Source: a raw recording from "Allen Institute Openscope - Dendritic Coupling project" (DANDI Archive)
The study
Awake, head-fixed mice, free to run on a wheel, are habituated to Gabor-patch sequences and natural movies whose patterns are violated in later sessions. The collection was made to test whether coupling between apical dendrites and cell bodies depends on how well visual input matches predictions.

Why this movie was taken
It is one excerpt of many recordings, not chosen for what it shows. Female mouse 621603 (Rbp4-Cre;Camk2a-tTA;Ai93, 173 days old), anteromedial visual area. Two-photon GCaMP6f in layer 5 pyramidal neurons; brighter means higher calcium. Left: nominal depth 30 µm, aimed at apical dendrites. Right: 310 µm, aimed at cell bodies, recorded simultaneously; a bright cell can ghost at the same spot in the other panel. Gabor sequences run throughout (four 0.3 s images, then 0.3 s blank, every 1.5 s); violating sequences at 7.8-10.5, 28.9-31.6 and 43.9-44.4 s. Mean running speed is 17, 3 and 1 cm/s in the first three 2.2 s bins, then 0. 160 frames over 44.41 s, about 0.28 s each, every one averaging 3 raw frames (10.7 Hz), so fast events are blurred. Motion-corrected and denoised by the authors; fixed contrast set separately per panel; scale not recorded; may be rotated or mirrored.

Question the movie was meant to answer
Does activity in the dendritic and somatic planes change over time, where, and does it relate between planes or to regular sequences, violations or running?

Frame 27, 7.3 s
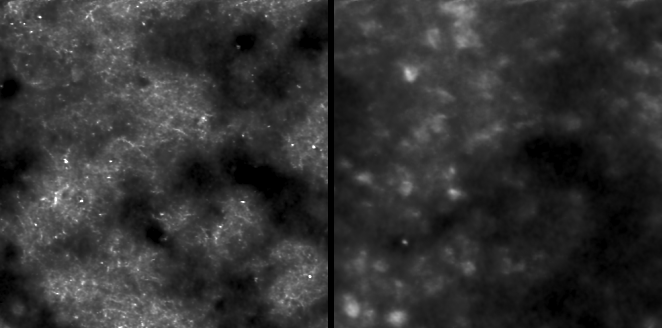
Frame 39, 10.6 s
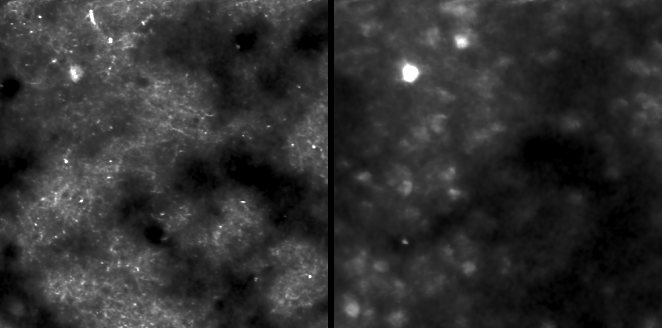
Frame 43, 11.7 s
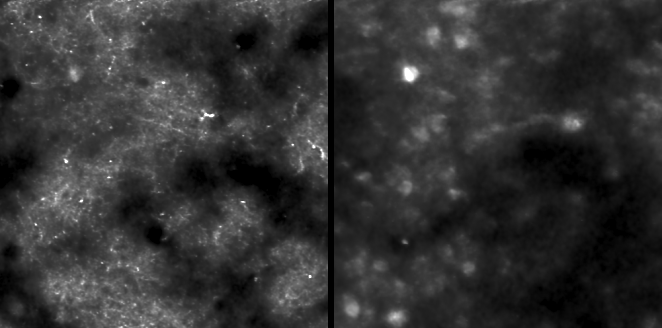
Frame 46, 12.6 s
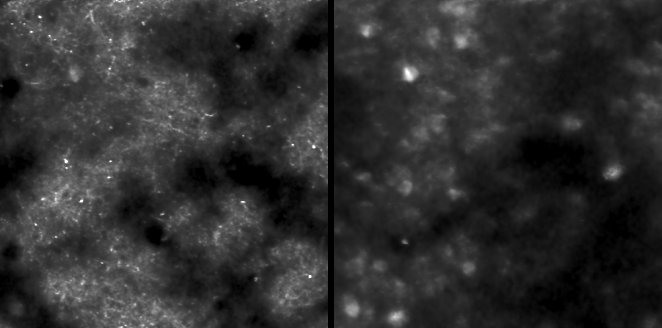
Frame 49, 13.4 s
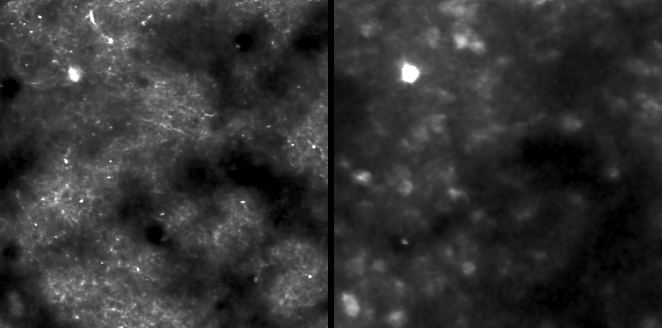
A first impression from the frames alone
The curved tuft process may lead its own soma, on two occasions. Seen: at 7.3 s several tuft processes, with a faint curved one, are already lit while the margin soma is not yet bright; the soma flares at 7.5 s. Again the curved process is faintly visible from 17.0-17.6 s, but the soma flares only at 18.2-18.4 s. Known: back-propagation alone should make the tuft follow or match the soma. Inference: subthreshold or dendrite-initiated calcium may precede and help trigger the burst in this cell. The second lead, about two to four frames, is more informative than the first, which is one frame. A weak contribution from another cell's overlapping branch, or slight focal change, could mimic it.

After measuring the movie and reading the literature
Dendrite's early glow is probably a denoising echo
The nerve-cell branch that seemed to light up before its cell body is most likely showing a faint echo of its own later flash, left by image processing that mixes about 30 raw frames (roughly 3 s) of past and future; the flashes themselves start together to within about a third of a movie frame in all four bursts measured.

Layer 5 pyramidal cells fire bursts that can light both the cell body and its distal tuft. The first reader saw a curved tuft process glowing before its presumed soma and asked whether dendritic calcium helps start the burst. The decisive test, the same traces before denoising, cannot be run here.

The glow is in the pixels. Before the 18.2 s burst the process goes from about 12 to 19 units by frame 58 and 28 by frame 65, while the soma stays at 63-78. At 7.3 s, however, the soma is already rising in the same frame. Over four of four bursts the half-rise differs by -0.15, +0.28, -0.08 and +0.04 frame, with no consistent sign.

The slow glow has a shape that biology would not easily give. It begins about ten movie frames before each burst and ends about ten after the last. The same shelf appears around isolated bright events in 12 of 12 panels from six movies and four mice; 1618 of 1775 non-independent detections are positive. Its edge lies at 29-31 raw frames at three frame rates, so it follows frame number, not seconds. Synthetic causal events show no shelf, and averaging three frames cannot make one. In this cell, seven of seven shelf steps best match the burst ten frames away, although support for the key step at frame 57 is only 0.74. A leak fitted to other bursts predicts at least as much glow as was seen in nearly the whole run-up to the second burst.

Some results do not fit neatly. The margin soma shows no clear shelf (0.082, -0.031, 0.046 of peak), one tuft ROI is inconsistent, and another fits a narrower window. Deep shelves are lower in six of six movies, which may help explain the soma, but that is untested. The asymmetry itself would make a tuft look early.

The inference is that the authors' denoising draws on about 30 frames on each side. The record does not name the method. SUPPORT, the nearest paper opened, states that methods predicting a frame from past and future frames become biased for fast signals. Only the measurement of the shelf in these movies adds to that.

The multi-frame dendritic lead is not supported. What remains is ordinary burst coupling between tuft and soma, as reported for layer 5. A lead below 0.28 s cannot be judged. In these six movies, dim pre-event activity should not be used to order compartments without raw data.

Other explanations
(a) Dendrite-initiated calcium before the soma, about 4% for the multi-frame lead. For: the glow follows this cell's branches, and the soma is flat at frames 57-65 with no clear shelf of its own. Against: the glow ends symmetrically about 10 frames after the last burst, its width follows frame count in 6 of 6 movies, the leak model leaves no excess, and burst half-rises differ by -0.15, +0.28, -0.08, +0.04 frame.
(b) Axial motion or focus, about 3%. For: slow on-off course; there is no z-stack to exclude it. Against: the off-cell pattern does not recur between episodes (r -0.04 to 0.13) and lateral shift is small.
(c) Another cell's overlapping branch, about 2%. For: 'spot' also brightens at frame 56 on its own. Against: curve, diag and sp2 share the shelf in 3 of 3 episodes.
(d) Slow subthreshold tuft signal, about 1%: would have to last about 30 frames at each of three rates.
(e) A lead shorter than 0.28 s in either direction: not testable here.
(f) Three-frame averaging alone: excluded as the cause of the long glow, since it put no signal into any earlier movie frame in simulation.

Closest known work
Nearest: PMC10555843 (SUPPORT; passages opened). It states that DeepInterpolation and DeepCAD-RT predict the current frame from past and future frames and become highly biased when signals are fast relative to frame rate. Same: the proposed mechanism. Differs: voltage imaging; no +/-30-frame shelf in the passages read. What is left is only a measurement of the shelf in these six movies.

PMC11519979 (DeepVID v2; passages opened): many input frames over-smooth traces and widen spikes. Differs: voltage imaging.

PMC12552699 (FAST; passages opened): general over-smoothing warning.

PMC10515957 (maskNMF; passages opened): cites DeepInterpolation; nothing on this artefact in those passages.

PMC8833814 (DeepInterpolation): could not be opened.

PMC6974354 (Francioni 2019; passages opened): almost all L5 tuft events are seen in the soma, while about 40% of somatic events attenuate toward the tuft. Same: agrees with the flashes here. Differs: GCaMP6s, V1.

PMC10860604 (passages opened): somata and dendrites not in the same neurons.

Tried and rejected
Focus change: off-cell pattern, registration and sharpness did not support it. Causal calcium decay: held-out R2 0.19-0.48, worse than a symmetric leak. Event-picking bias: no rule at +/-10 frames, and synthetic events give no shelf. Three-frame averaging or excerpting: averaging cannot spread signal past its own bin, and the bursts lie well inside the excerpt. Expected but not found: a clear shelf in the margin soma. Not clean: half-width 7 in 'sp2' and variable 'spot'. 157 of 1775 detections show no positive shelf. Not possible: raw un-denoised traces, plane-timing correction, opening the DeepInterpolation paper.

